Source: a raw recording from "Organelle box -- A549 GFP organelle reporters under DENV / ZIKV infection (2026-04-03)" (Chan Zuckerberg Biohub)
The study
Live A549 human lung adenocarcinoma cells, each well carrying one GFP-tagged organelle marker, were filmed in two uninfected wells and in wells given Dengue or Zika virus. The collection allows an organelle's appearance to be compared across these conditions over time.

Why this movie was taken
It is one of 16 uninfected control fields for this marker (wells A2 and B2; this one is B2), alongside 9 Dengue and 9 Zika fields. It was not chosen for any event. Left panel: GFP-tagged NCLN, an endoplasmic reticulum marker, as a maximum projection that may not span the cells' whole depth. Right panel: label-free phase of the same field, one plane. Spinning-disk confocal, 0.352 µm per pixel. There are only 4 frames, at 0, 6, 12 and 18 h after the first, so cells can move, divide or detach unseen between them. Filming began a few hours after virus was added to the infected wells; none is listed for this well. GFP is shown with gamma 0.7 and fixed contrast, and the brightest parts can saturate. Bleaching, drift and focus are uncorrected. No channel reports infection or marks nuclei. Fields of one well may overlap and are not independent replicates.

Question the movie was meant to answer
Without virus, do the ER marker's brightness and distribution, and the cells' number, shape and position, change over 18 h, and if so how?

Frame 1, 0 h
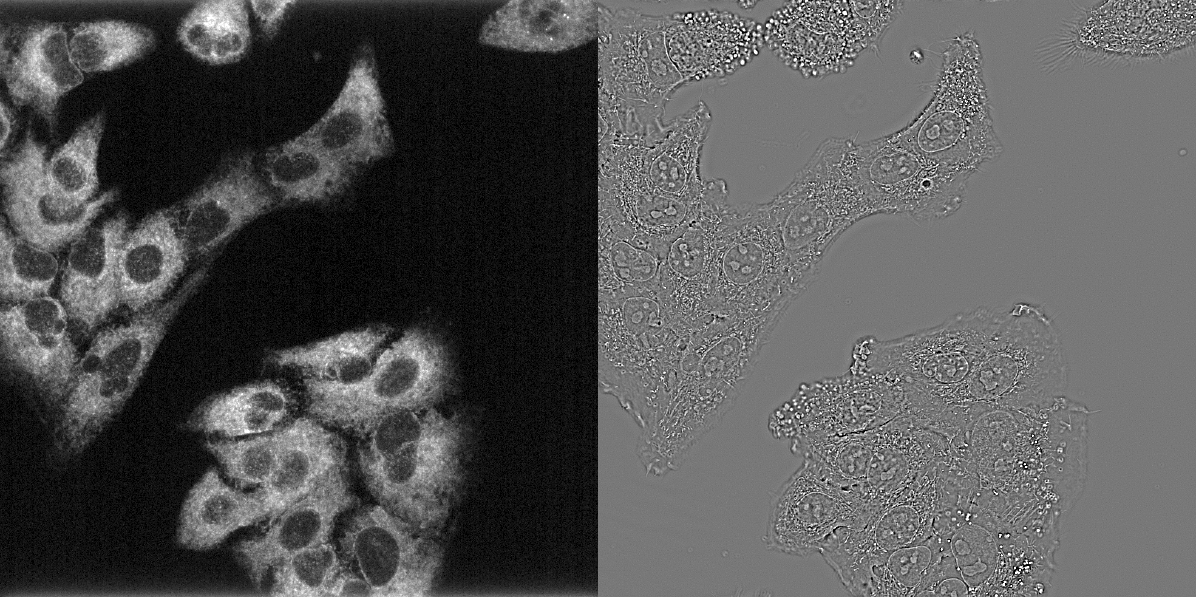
These A549 cells carry GFP on NCLN (nicalin), an ER membrane protein that, from other work, belongs to a complex working beside the Sec61 channel as multi-spanning proteins are inserted. The marker therefore maps the ER, which is continuous with the nuclear envelope. Dengue and Zika viruses replicate on remodelled ER membranes, so this virus-free well shows how much the ER and cells change over 18 h through growth, crowding and movement alone.

At the start, roughly two dozen or more cells grow as epithelial islands with bare substrate between them. NCLN fills the cytoplasm as a fine, dense mesh, leaves the nuclei dark and outlines some nuclear envelopes. It is strongest around nuclei and fades toward thin margins; the lower island's outer lamella, visible in phase, extends past most of the ER signal, as expected where flat cytoplasm holds little ER. Brightness varies moderately between neighbours, probably from differences in expression and cell thickness. Small dark pockets beside some nuclei may be vacuoles or nuclear lobes.

Most cells are spread, with clear nucleoli, and none is obviously in mitosis. A few are compact and granular, and one apart from the islands bears fine fibres, either retraction fibres or filopodia, hinting at movement that a single frame cannot confirm.

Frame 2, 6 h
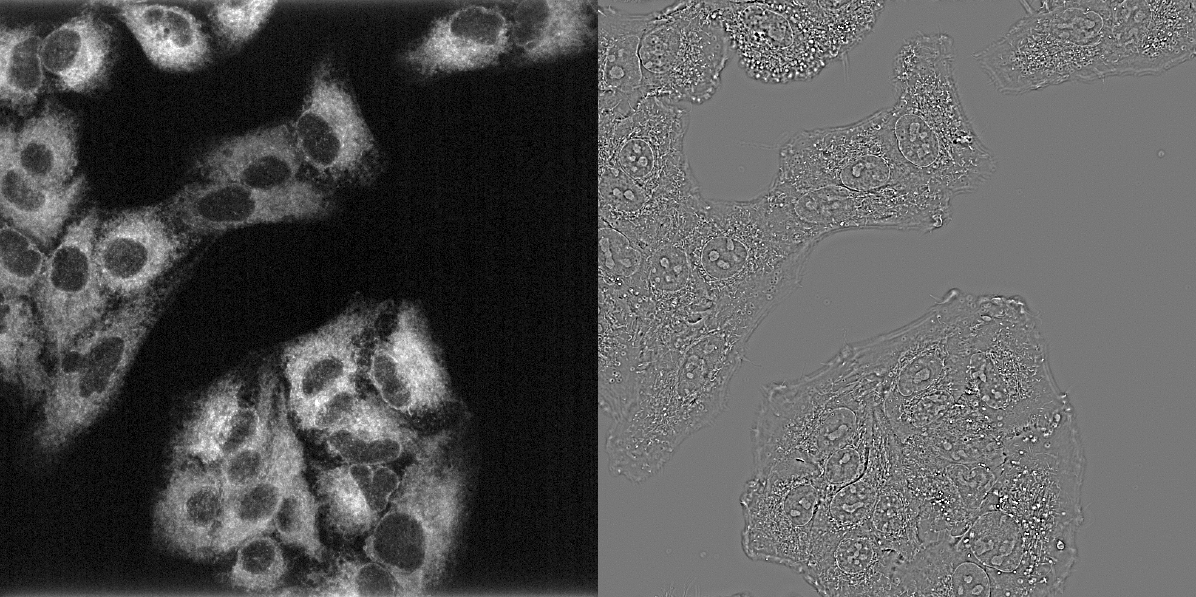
Over six hours the epithelial islands reorganise while their ER keeps its basic layout, as expected of uninfected, motile A549 cells. The lower island rearranges most: the compact granular cell at its edge is no longer distinct and has probably flattened into the sheet, and the ragged margin becomes a nearly continuous lamella, suggesting coordinated spreading. Its outer edge advances about 10 µm over the substrate. Inside, nuclei sit closer together and several look elongated or lobed, probably squeezed by neighbours, although a lobed nucleus was already present there at 0 h. More nuclei are visible, but unseen division and rearrangement cannot be separated. In the upper arm, cells once in file now lie partly side by side.

NCLN still forms a perinuclear mesh without obvious overall dimming. Some cells hold brighter ER on one side of an off-centre nucleus, probably where cytoplasm is thicker.

Two cells now occupy the fibre-bearing cell's area, through division, arrival or entry from beyond the field edge, since the field itself shifted about 7 µm. A broad lamella extends where the fibres pointed. That would fit protrusive filopodia, but cells also respread along retraction fibres after mitosis (PMC7614879), so the fibres' identity stays open.

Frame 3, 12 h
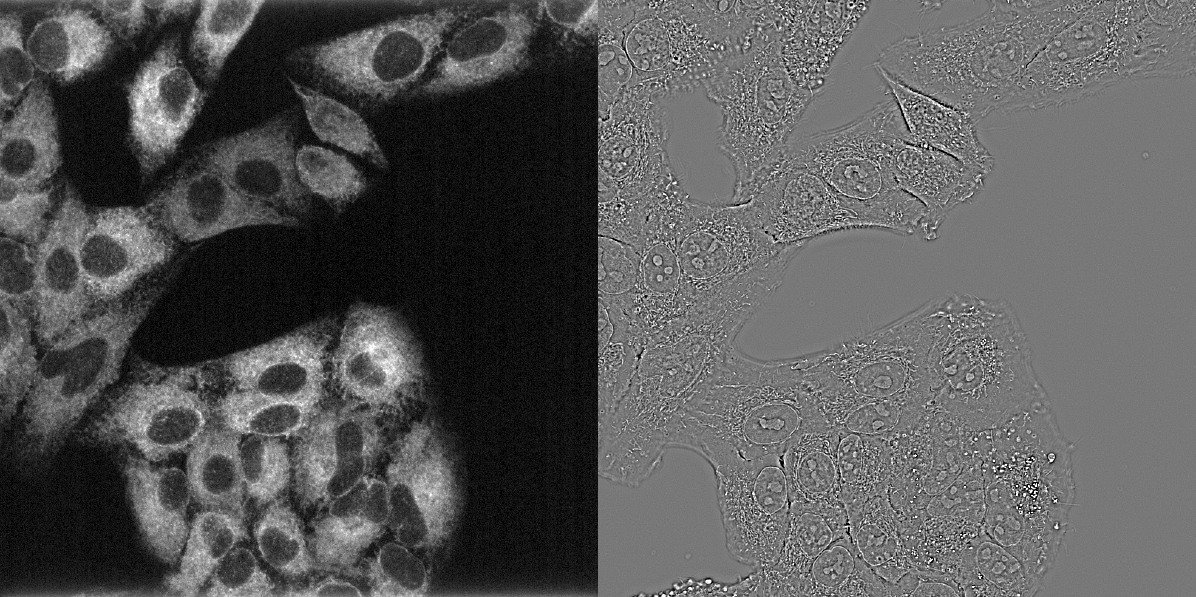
The islands are merging into one sheet. A thin lamella now joins the left and lower islands, with little NCLN in it, so flat, ER-poor cytoplasm probably made contact before the ER-rich cell bodies followed. The joined margin forms smooth concave arcs, which would fit contractile tension, perhaps from actomyosin spanning several cells, though nothing here reports it. A cell from the upper group has extended down to the arm, and the upper-right pair has spread to meet its tip.

At that tip, two small cells with sharp phase borders replace one larger cell while the arm's other two nuclei remain. They are probably daughters from an unseen division, still respreading. Their NCLN is roughly 30% weaker than in the cell they replace, though still brighter than in the arm's other two cells; ER partitioning or cell shape could explain the drop.

In the lower island, cells pack more like cobblestones; several nuclei are rounder, while others stay elongated or deeply notched, with NCLN lining the clefts as nuclear envelope would. In the left island, a dark pocket that lay beside one nucleus at 0 and 6 h now joins it, so it was probably a nuclear lobe rather than a vacuole. One edge cell gathers refractile granules, perhaps lipid droplets or vacuoles, without obvious ER collapse. NCLN remains a perinuclear mesh of broadly similar brightness.

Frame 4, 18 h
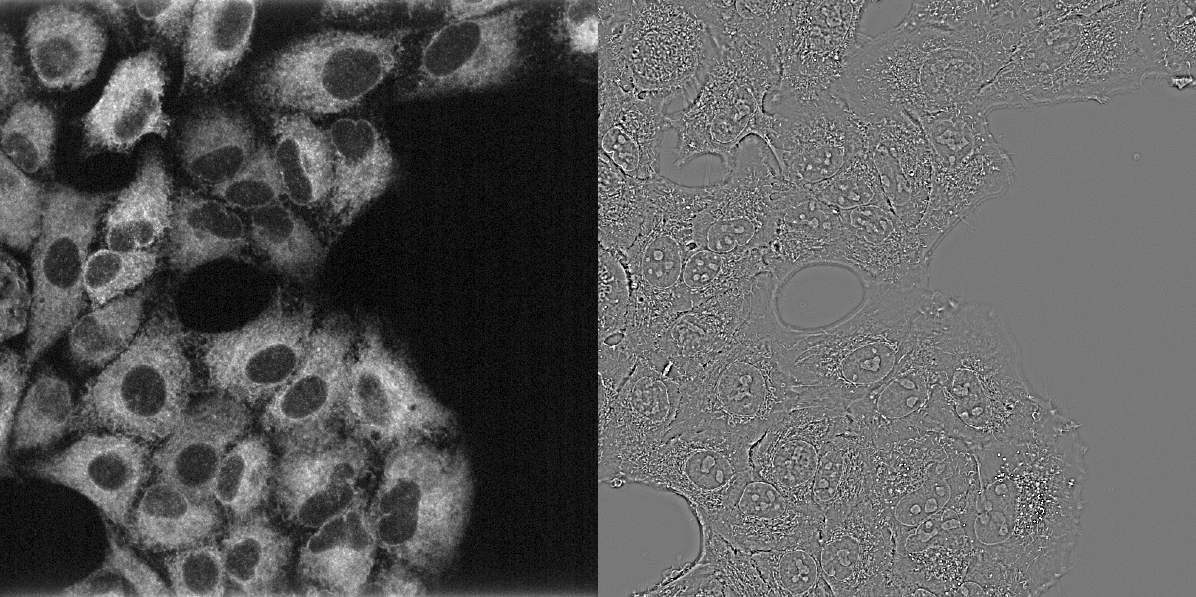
The islands have joined into one sheet, though about a quarter of the field is still bare. The arm and lower island now meet across a thin, ER-poor lamella that encloses a smooth-edged oval hole of roughly 30 by 20 µm. Lamellar crawling, actomyosin tension around the rim, or both could have narrowed it; other epithelia use both (PMC4510701). Most newly covered ground lies between islands, but the outer margin beside the granular cell also creeps about 6 µm outward over the substrate, so cells still spread into free space.

Proliferation probably contributes: four dim-NCLN cells sit where two did at 12 h, and two bright cells lie where one did at the arm's base. In the left island, two small cells with indistinct nuclei flank the former place of the large cell with the lobed nucleus, probably its recent daughters. Matching marker levels suggest sister pairs, although no mitosis was caught and arrivals remain possible. A rounded cell at the field edge could be entering division or detaching.

The small tip cells have spread, with larger, clearer nuclei and brighter NCLN, consistent with daughters recovering after division. The other probable sisters show no comparable dimming against the cells they replaced, so a temporary drop is not shown to be general.

The granular cell keeps its granules and ER mesh. Without virus, crowding changed over 18 h, while NCLN stayed perinuclear and declined only slightly overall.

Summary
In these uninfected A549 cells, NCLN marks an ER continuous with the nuclear envelope. The ER kept a perinuclear mesh while the cells spread, rearranged and filled space around it. At 0 h, epithelial islands were separated by bare substrate. By 6 h the lower island had rearranged behind a broad lamella, and cells in the arm lay partly side by side. By 12 h a thin, ER-poor lamella joined the left and lower islands, so flat cytoplasm probably bridged the gap ahead of the ER-rich cell bodies. Two small cells at the arm's tip, dimmer than the cell they replaced, were probably daughters of an unseen division. By 18 h the arm and lower island had also joined around an oval gap, although bare areas remained at the right, lower left and upper left. New closely placed cells with similar NCLN levels, including two in place of a large cell with a lobed nucleus, suggest further division, but arrivals cannot be excluded. The tip cells had spread and brightened, consistent with recovery after division.

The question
Partly answered. NCLN remained a perinuclear mesh in all four frames without collapse. Its typical displayed brightness, corrected for gamma, fell only about 10% over 18 h. Two other uninfected fields also declined, one by a similar amount and one more, so infection is not needed for such a fall; bleaching, focus and spreading cannot be separated. Individual cells varied more, as the tip pair shows at 12 and 18 h. Cell number in the field rose modestly, from high twenties to mid or high thirties by rough nuclear count, through division, arrival or both. On ground visible throughout, cell cover rose from about 53% to 79%. The islands joined between 6 and 18 h, and cells became more cobblestone-like in the lower island by 12 h. Its outer margin also advanced, by roughly 18 µm beside the granular cell, an advance largely hidden by a 16 µm drift of the field. Six-hour gaps prevent reliable tracking. One control field cannot establish what differs in Dengue or Zika wells.

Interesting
1. The gaps had smooth concave edges at 12 h and an oval rim at 18 h. This could mean a shared actomyosin cable under tension, though crawling could also close gaps. In MDCK cells the ER forms sheets at concave edges and tubules at convex ones (PMC12527913); whether it does so here is not resolved. Confidence is moderate for tension, low for a cable. Image F-actin and phosphorylated myosin, cut the rim by laser, or inhibit myosin or Arp2/3.

2. The arm-tip cells were small and about 30% dimmer than their predecessor at 12 h, then spread and brighter at 18 h. The other probable sister pairs showed no such drop, so any effect of division on NCLN may be brief or specific to this pair, through cell geometry, ER content or marker synthesis. It could still confuse infection comparisons. Confidence is moderate for division, low for the cause. Film every 5–10 minutes with a nuclear marker and measure NCLN over full cell volume alongside a second ER marker.

3. Some nuclei were notched, lobed or elongated, with NCLN lining the clefts, from 0 h onward. Crowding could deform them, but their presence before the islands joined suggests that some irregularity is intrinsic. One such cell was probably replaced by two daughters by 18 h, so a lobed nucleus may not prevent division. Confidence is high for shape, low for cause. Image lamin and DNA in 3D at controlled cell densities.

